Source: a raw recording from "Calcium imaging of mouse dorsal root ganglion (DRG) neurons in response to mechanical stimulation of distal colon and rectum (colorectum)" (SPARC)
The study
The authors record mouse sensory neurons in DRGs from T12 to S1, ex vivo and still connected to the distal colon and rectum, during mechanical stimulation (distension, mucosal shear) and chemical stimulation of the gut, to characterise colorectal afferents and map their locations.

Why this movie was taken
It is one of many recordings, collected ganglion by ganglion and stimulus by stimulus; nobody chose it for what it shows. It is an L2 DRG of a male mouse, 17.2 weeks, saline group. The stimulus, read from the file name, is fluid flow along the colorectal lining (mucosal shear); onset times are not recorded. VGLUT2 neurons express GCaMP6f (brighter when calcium rises); only a small share of a ganglion's neurons serve the colon. Widefield. Top: fluorescence, reduced in size. Bottom: same field, aligned, each spot's rise over baseline relative to its surroundings (black none, white 4%), lightly smoothed; it hides field-wide changes, and focus shifts, movement, debris or dust can light it up. 175 frames, 0 to 34.8 s, one kept in 12, so brief events may be missed. Scale not recorded.

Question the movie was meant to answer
Do any neurons in this ganglion change calcium during colorectal mucosal shear, and if so where and when?

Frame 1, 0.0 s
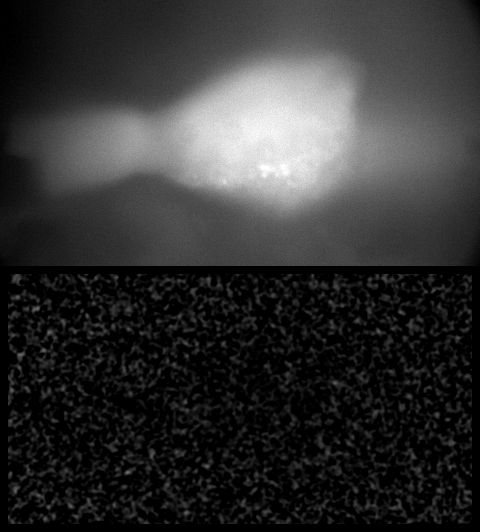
The L2 dorsal root ganglion is a capsule packed with sensory cell bodies, seen here as the swollen, glowing mass that narrows at one end into a thick nerve or root trunk and continues at the other into a fainter, out-of-focus one; the frame does not show which is central. Each neuron sends one axon branch to the periphery and another to the spinal cord. For the few that serve the colorectum, flow along the mucosa may deform endings in the gut wall, directly or through signals from the epithelium. Known from other work, the resulting spikes travel up the axon and can invade the soma, opening voltage-gated calcium channels; in mouse DRG, GCaMP6f follows single spikes up to about 4 Hz and sums them above that (PMC6513768). The experiment asks whether shear does this here, and in which cells.

No neuron can yet be called active. The strongest speck inside the ganglion lies near its broad-end margin, but the grain is so coarse in this frame that similar specks appear outside the tissue, where there are no neurons. A cluster of probable somata near one margin stands out in raw fluorescence, but steady brightness could mean more GCaMP6f, higher resting calcium, sharper focus or autofluorescence, so it is not evidence of firing. Whether flow has begun is unknown.

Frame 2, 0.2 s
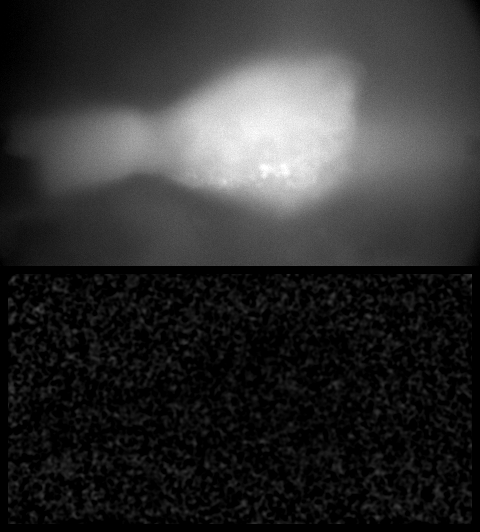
One neuron near the ganglion's broad-end margin may already hold slightly raised calcium. The strongest speck inside the ganglion stays in the same place over this fifth of a second, while the grain weakens everywhere, including outside the ganglion, so the noise falls and the speck remains. At about half a percent it is at the limit of detection, and two frames cannot separate a weakly firing cell from chance. The cluster of bright somata near the other margin gives no matching spot, which fits a steady difference between cells better than ongoing firing.

In other neurons GCaMP6f brightens within about a tenth of a second of a spike burst, so a strong response starting early in this interval should have begun to show, and none does. A single spike, or a cell deep in the out-of-focus tissue, could still be missed. If the marginal cell is active, its firing began before the recording did, and with flow onset unknown it could be spontaneous or already driven.

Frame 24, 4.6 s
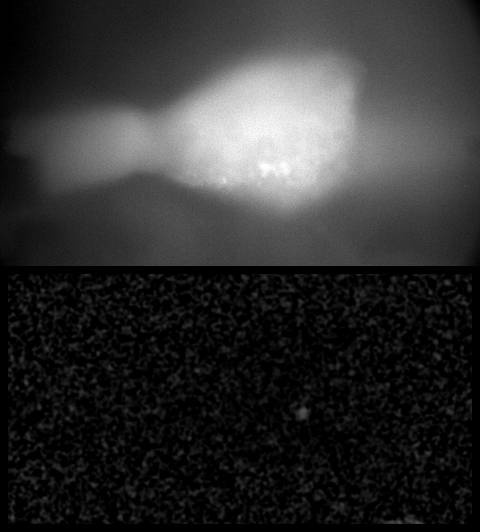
One neuron inside the ganglion has begun to fire strongly. Its soma-sized calcium rise starts at about 2.2 to 2.4 s, reaches about 1.5% by 3.6 s and is still there at 4.6 s, always in the same place, deeper in the ganglion than the bright marginal cluster and toward its broad end. A focus shift should have changed the sharp-edged cluster first, yet those cells keep their contrast. GCaMP6f would fade noticeably over two seconds after one brief burst, so repeated spikes are probably reloading the soma. Haze from neighbouring cells dilutes the rise, so the true change is larger.

It is not the first cell active. The neuron near the broad-end margin keeps a weak rise of about 0.5 to 0.8% through most of this interval, too persistent for grain, and a third, fainter spot deeper in the ganglion shows until about 3.2 s.

At 4.6 s the whole ganglion jerks slightly and stays displaced. If that is the gut and nerves being tugged as flow starts, the strong cell began firing more than two seconds earlier, so its onset would be spontaneous or triggered by something else. The patch along the field's edge lights up with this jerk, outside the ganglion, so it is an alignment effect.

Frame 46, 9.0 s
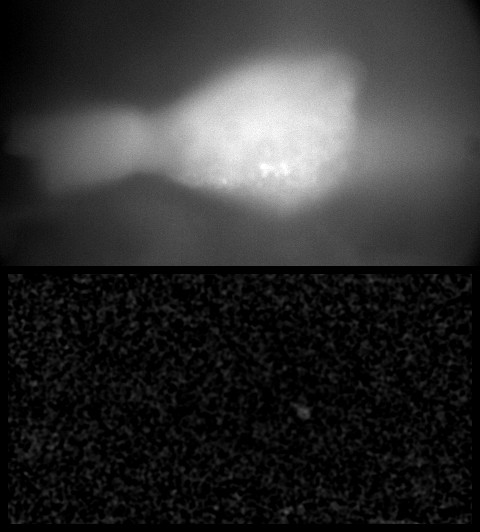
The strongly active neuron keeps its calcium raised through this interval, at roughly 1.5 to 2%, with crests near 5.4 and 8 s and no return to baseline. That makes more than six seconds of elevation. The plateau fits continuing firing, with calcium entry balancing pumping and buffering; the crests could be moments of faster firing, since GCaMP6f in DRG somata sums spikes above about 4 Hz (PMC6513768). Slow clearance after one early burst would decay steadily and does not fit.

The neuron near the broad-end margin does the opposite: its weak rise fades and is gone by about 6.5 s. If the jerk at 4.6 s marked the start of flow, shear neither started the strong cell's bout nor excited the marginal one, though it may help to sustain the bout. Tonic firing would suit a slowly adapting ending, but a cell already active beforehand could plateau in the same way. No further neuron joins and the bright cluster stays silent, so this is not a ganglion-wide response.

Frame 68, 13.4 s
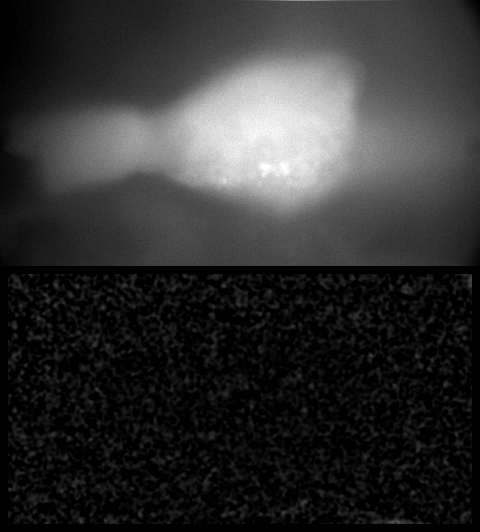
The strongly active neuron's calcium falls, so its long bout is ending. The rise shrinks from about 1.5% at 9.0 s to about 1% at 10.2 s, lingers at 0.6 to 0.8% from 10.8 to 11.8 s and dips close to baseline near 12.4 s. The bout lasted roughly ten seconds. A decline spread over three seconds is slower than GCaMP6f's own fade after firing stops, so spiking probably slowed gradually and then became too sparse to keep the soma loaded. By 13.2 to 13.4 s the same spot has crept up again to well under 1%, which suggests a few more spikes.

An adapting ending would slow down like this, and so would a spontaneous bout running out. A brief local focus change is less likely, since the nearby bright somata keep their sharpness and give no signal. No other neuron becomes clearly active; the neuron near the broad-end margin stays at baseline.

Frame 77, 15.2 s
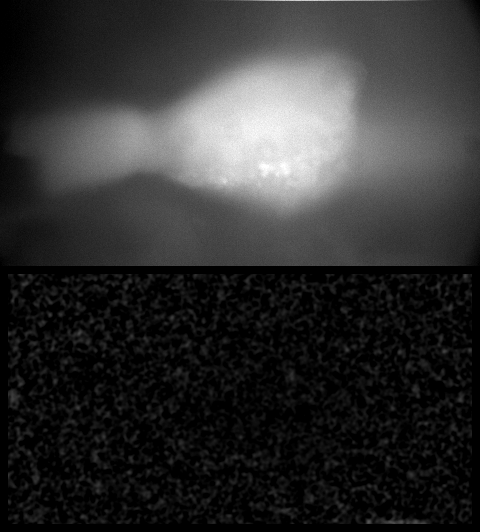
A different neuron has switched on. From 14.2 to 14.4 s a soma-sized calcium rise appears deeper in the ganglion than the first strong cell, farther from the bright marginal cluster and about three to four soma widths from the first cell. It reaches about 0.8 to 0.9% within half a second, perhaps after a small foot from about 13.2 s, and is still there at 15.2 s. A weak rise stood at this site during the first three seconds of the recording, so this cell is probably active for a second time. Its spot is fainter and less crisp than the first cell's, as expected of a soma lying deeper in the haze.

The first cell takes no part: its weak return fades after 14.2 s and is back at baseline by 15.0 s. Two neurons turning on and off separately are hard to explain by movement or focus, and the ganglion is still during this second. If flow is running, the second cell starts about ten seconds after the jerk at 4.6 s, late for a simple response to flow onset. It could respond to a later change in flow or gut wall, or be spontaneous. The bright somata remain silent.

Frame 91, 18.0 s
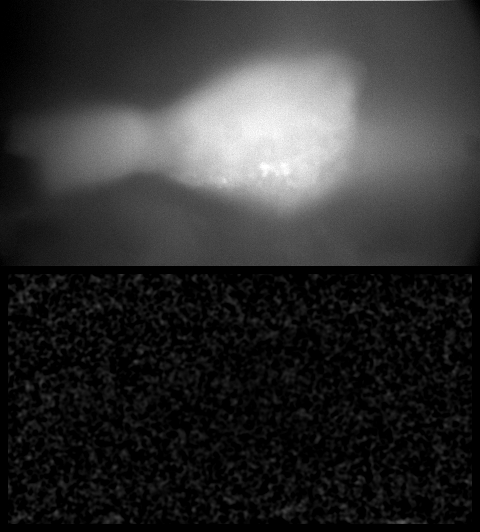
The second neuron holds its calcium raised through most of this interval, a plateau of about 0.8% that lasts from 15.2 to 17.6 s and weakens slightly by 18.0 s. With the second before it, this makes more than three seconds, too long for one short burst, so repeated spikes are probably topping up the soma as they did in the first cell's longer bout. One noisy frame would be unconvincing, but the spot keeps the same place and no quiet part of the ganglion gives a signal like it.

The first strong cell is close to baseline from 15.0 to about 16.4 s and then starts to creep up, reaching about half a percent by 17.4 to 18.0 s. The two cells are therefore active at different times, which argues against a shared drift and for separate firing. Endings in different parts of the gut wall could meet flow or wall movement at different moments, but two independently spontaneous cells would look the same. The bright somata and the neuron near the broad-end margin give no signal.

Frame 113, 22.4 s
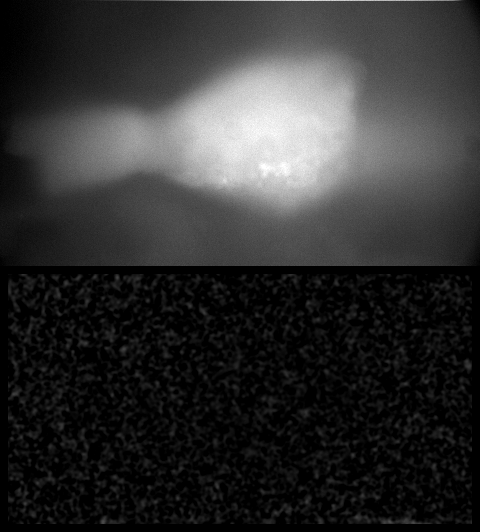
The first strong neuron fires again while the second stays weakly active, so two cells are now raised together. The first cell's calcium climbs by 18.2 to 18.4 s to about 1%, holds for about a second and falls steeply after 19.2 s. A plateau of about a second suggests a short train of spikes and not a single one. It does not go fully quiet afterwards: apart from a dip near 20.6 s, a rise of roughly half a percent persists to 22.4 s, as sparse spikes would give.

The second cell hovers around 0.5 to 0.9%, slowly weakening toward 22 s. Its small ups and downs are too close to noise to count as separate bursts. The tissue does not move during these seconds, which makes drift an unlikely cause for either signal. Endings excited by fluctuations in flow could produce this intermittent firing, and so could spontaneous activity. The bright somata and the neuron near the broad-end margin remain silent.

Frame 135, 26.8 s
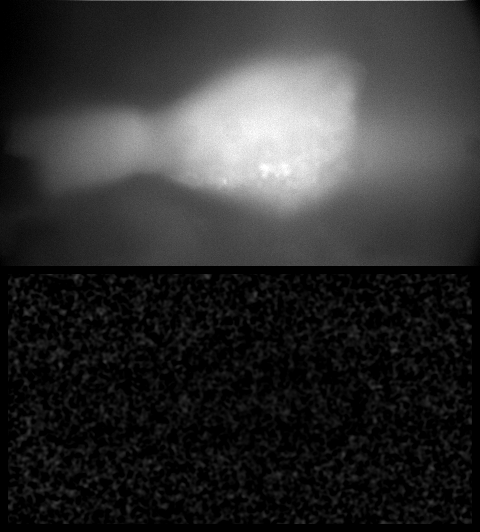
The first strong neuron fires another clear bout and then runs down. Its calcium climbs from 22.4 s to about 1.1% at 22.8 to 23.0 s, as large as the bout at 18.2 to 19.4 s, and then declines over about three seconds, through 0.8% near 24 s to about 0.3% at 26 s. The fast start and slow tail suggest a short train of spikes followed by thinning firing and calcium removal. This bout begins about four and a half seconds after the last, perhaps a slow rhythm, but two intervals are too few to tell.

The second neuron's weak elevation ends at about 24.5 s. As both cells subside, the ganglion itself starts to move back from 26.2 s, reversing the jerk at 4.6 s. If these movements mark flow starting and stopping, flow lasted about 21.6 s and both cells were quieting shortly before it stopped. That timing fits firing helped by flow that adapts, but it does not prove it. The bright somata stay silent and no further neuron joins.

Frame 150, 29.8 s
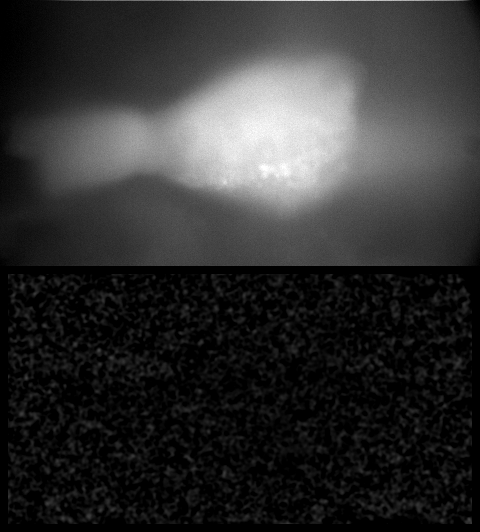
The ganglion falls quiet. The first strong neuron's last trace of raised calcium, about 0.3% at 27 s, is gone by about 27.6 s, and it stays at baseline to 29.8 s. The second neuron and the one near the broad-end margin show nothing convincing either. Any remaining spikes are too few or too widely spaced for GCaMP6f to register through this haze.

The first cell's two previous bouts began about four and a half seconds apart, so another might have been due near 27 s if the cell were a regular burster. None comes. Over the same seconds the ganglion slides back past the position it held before 4.6 s. If flow has stopped, losing its excitation would explain the missing bout, but a spontaneous bout that had run its course would look the same. The bright marginal somata keep their raw brightness without any matching rise, again consistent with a steady difference between cells and not with ongoing changes in firing.

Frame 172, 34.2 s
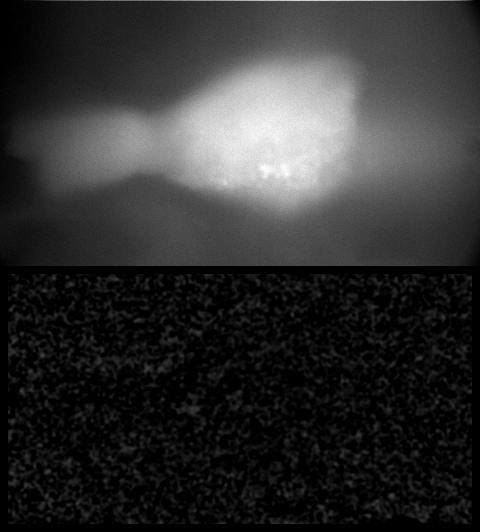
All three neurons that were active earlier stay at baseline. For the first strong cell this extends its silence to between six and seven seconds, clearly longer than the gaps between its earlier bouts, so its firing has stopped or become too sparse to detect. The bright marginal somata also give no signal.

A faint patch near the ganglion's narrow neck is not a second wave of activity. It is crescent-shaped and sits on the rim of a round shadow that stays fixed while the tissue moves. It was also present before the jerk at 4.6 s, vanished while the ganglion was displaced, and came back once the ganglion slid back after 26.2 s. It therefore follows tissue position, as the edge of a dust shadow on the optics would, and not calcium. The weak band along the adjoining trunk comes and goes in the same way. Nothing here counts as a response to shear or to its ending.

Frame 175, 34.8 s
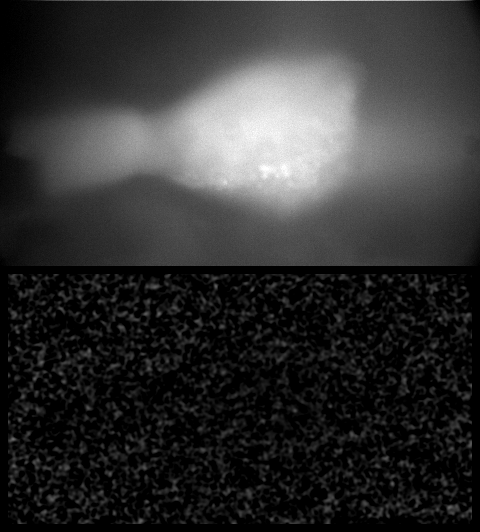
The ganglion ends the recording quiet, with no neuron showing a convincing calcium rise. The patch near the narrow neck is only the edge of a fixed shadow made visible by the tissue's changed position, and it remains faintly present among the grain. That grain coarsens across the whole field at 34.8 s, inside and outside the tissue, so this is measurement noise that could hide a small signal.

The first strong cell has been silent at this sensitivity for about seven seconds. Overall, three neurons probably changed their calcium: one near the broad-end margin, weakly raised from the start and quiet by about 6.5 s; the strong cell, with a bout from about 2.3 to 12 s and shorter ones near 18.2 and 22.6 s; and a deeper cell, active weakly at first and again from about 14.2 to 24.5 s. Sparse colonic afferents would fit, but two of them were active before the ganglion's movement at 4.6 s, so at least some of this firing is probably not evoked by shear. The bright marginal somata never responded detectably, so their brightness is no sign of shear sensitivity.

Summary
Each sensory neuron in this L2 ganglion has a peripheral axon branch and a branch to the spinal cord. Known from other work, flow over the colorectal lining can excite some colonic endings, and GCaMP6f in the soma reports the spikes (PMC6513768). L2 lies just below the T10 to L1 ganglia where tracing places most splanchnic colorectal neurons (PMC12401814), so few such cells are expected.

Three neurons probably changed their calcium, at different times. One near the broad-end margin was weakly raised (0.5 to 0.8%) from the start and quiet by about 6.5 s. A second, deep to the bright marginal cluster, rose at about 2.3 s, held 1.5 to 2% to 9 s and fell close to baseline by 12.4 s; after a weak return near 13 to 14 s it fired shorter bouts of about 1% from about 18.2 and 22.6 s, and was silent from about 27.6 s. A third, three to four soma widths from the second and deeper in the ganglion, was weakly active until about 3.2 s and again, at up to 0.9%, from 14.2 to about 24.5 s. The bright marginal somata never responded.

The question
Partly. Neurons do change calcium, and the movie shows where and when; the 5.8 s frame shows the strong cell, the 14.8 s frame the deeper one, and the last seven seconds neither.

Whether shear caused it is not shown. The ganglion jerks at 4.6 s and moves back from 26.2 s. Another L2 shear recording at a different depth moves at the same times, and L5 and T13 shear recordings in other mice show similar movements about 22 s apart, so these movements probably mark flow on and off. If so, the strong cell and the marginal cell were active before flow, which argues against shear as the trigger of their first activity. The long bout of the third cell, and the later bouts of the strong one, fall inside the flow period and end near its close, so shear may have contributed. Silence elsewhere is weak evidence: haze dilutes signals, single spikes may be missed, and the map hides field-wide changes.

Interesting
First, the strong cell's main bout began about two seconds before the movement that probably marks flow onset. I am confident of the order, less so that the movement marks flow. Spontaneous firing, or filling of the gut before the valve opens, could explain it. Logged valve times and no-flow recordings would separate these.

Second, the strong and the deeper cell fired largely out of step: the deeper one switched on as the first was subsiding. That rules out one shared drift. Endings meeting flow or gut contractions at different places, or two independently spontaneous cells, would both fit. The spot near the broad-end margin also shows a lasting rise in a distension recording of the same field, from about 12 s, so that cell is not silent under other conditions; whether it responds to stretch is uncertain. Retrograde tracer from the colon would show whether any of the three serves it.

Third, the brightest marginal somata stayed steady while cells that do not stand out in raw fluorescence changed. They may hold more GCaMP6f, autofluorescent pigment or high resting calcium. I am confident they gave no detectable rise, but not why. Potassium depolarisation and imaging at a calcium-insensitive wavelength would help. The faint crescent near the neck is a fixed shadow's edge exposed by tissue movement, not a cell.

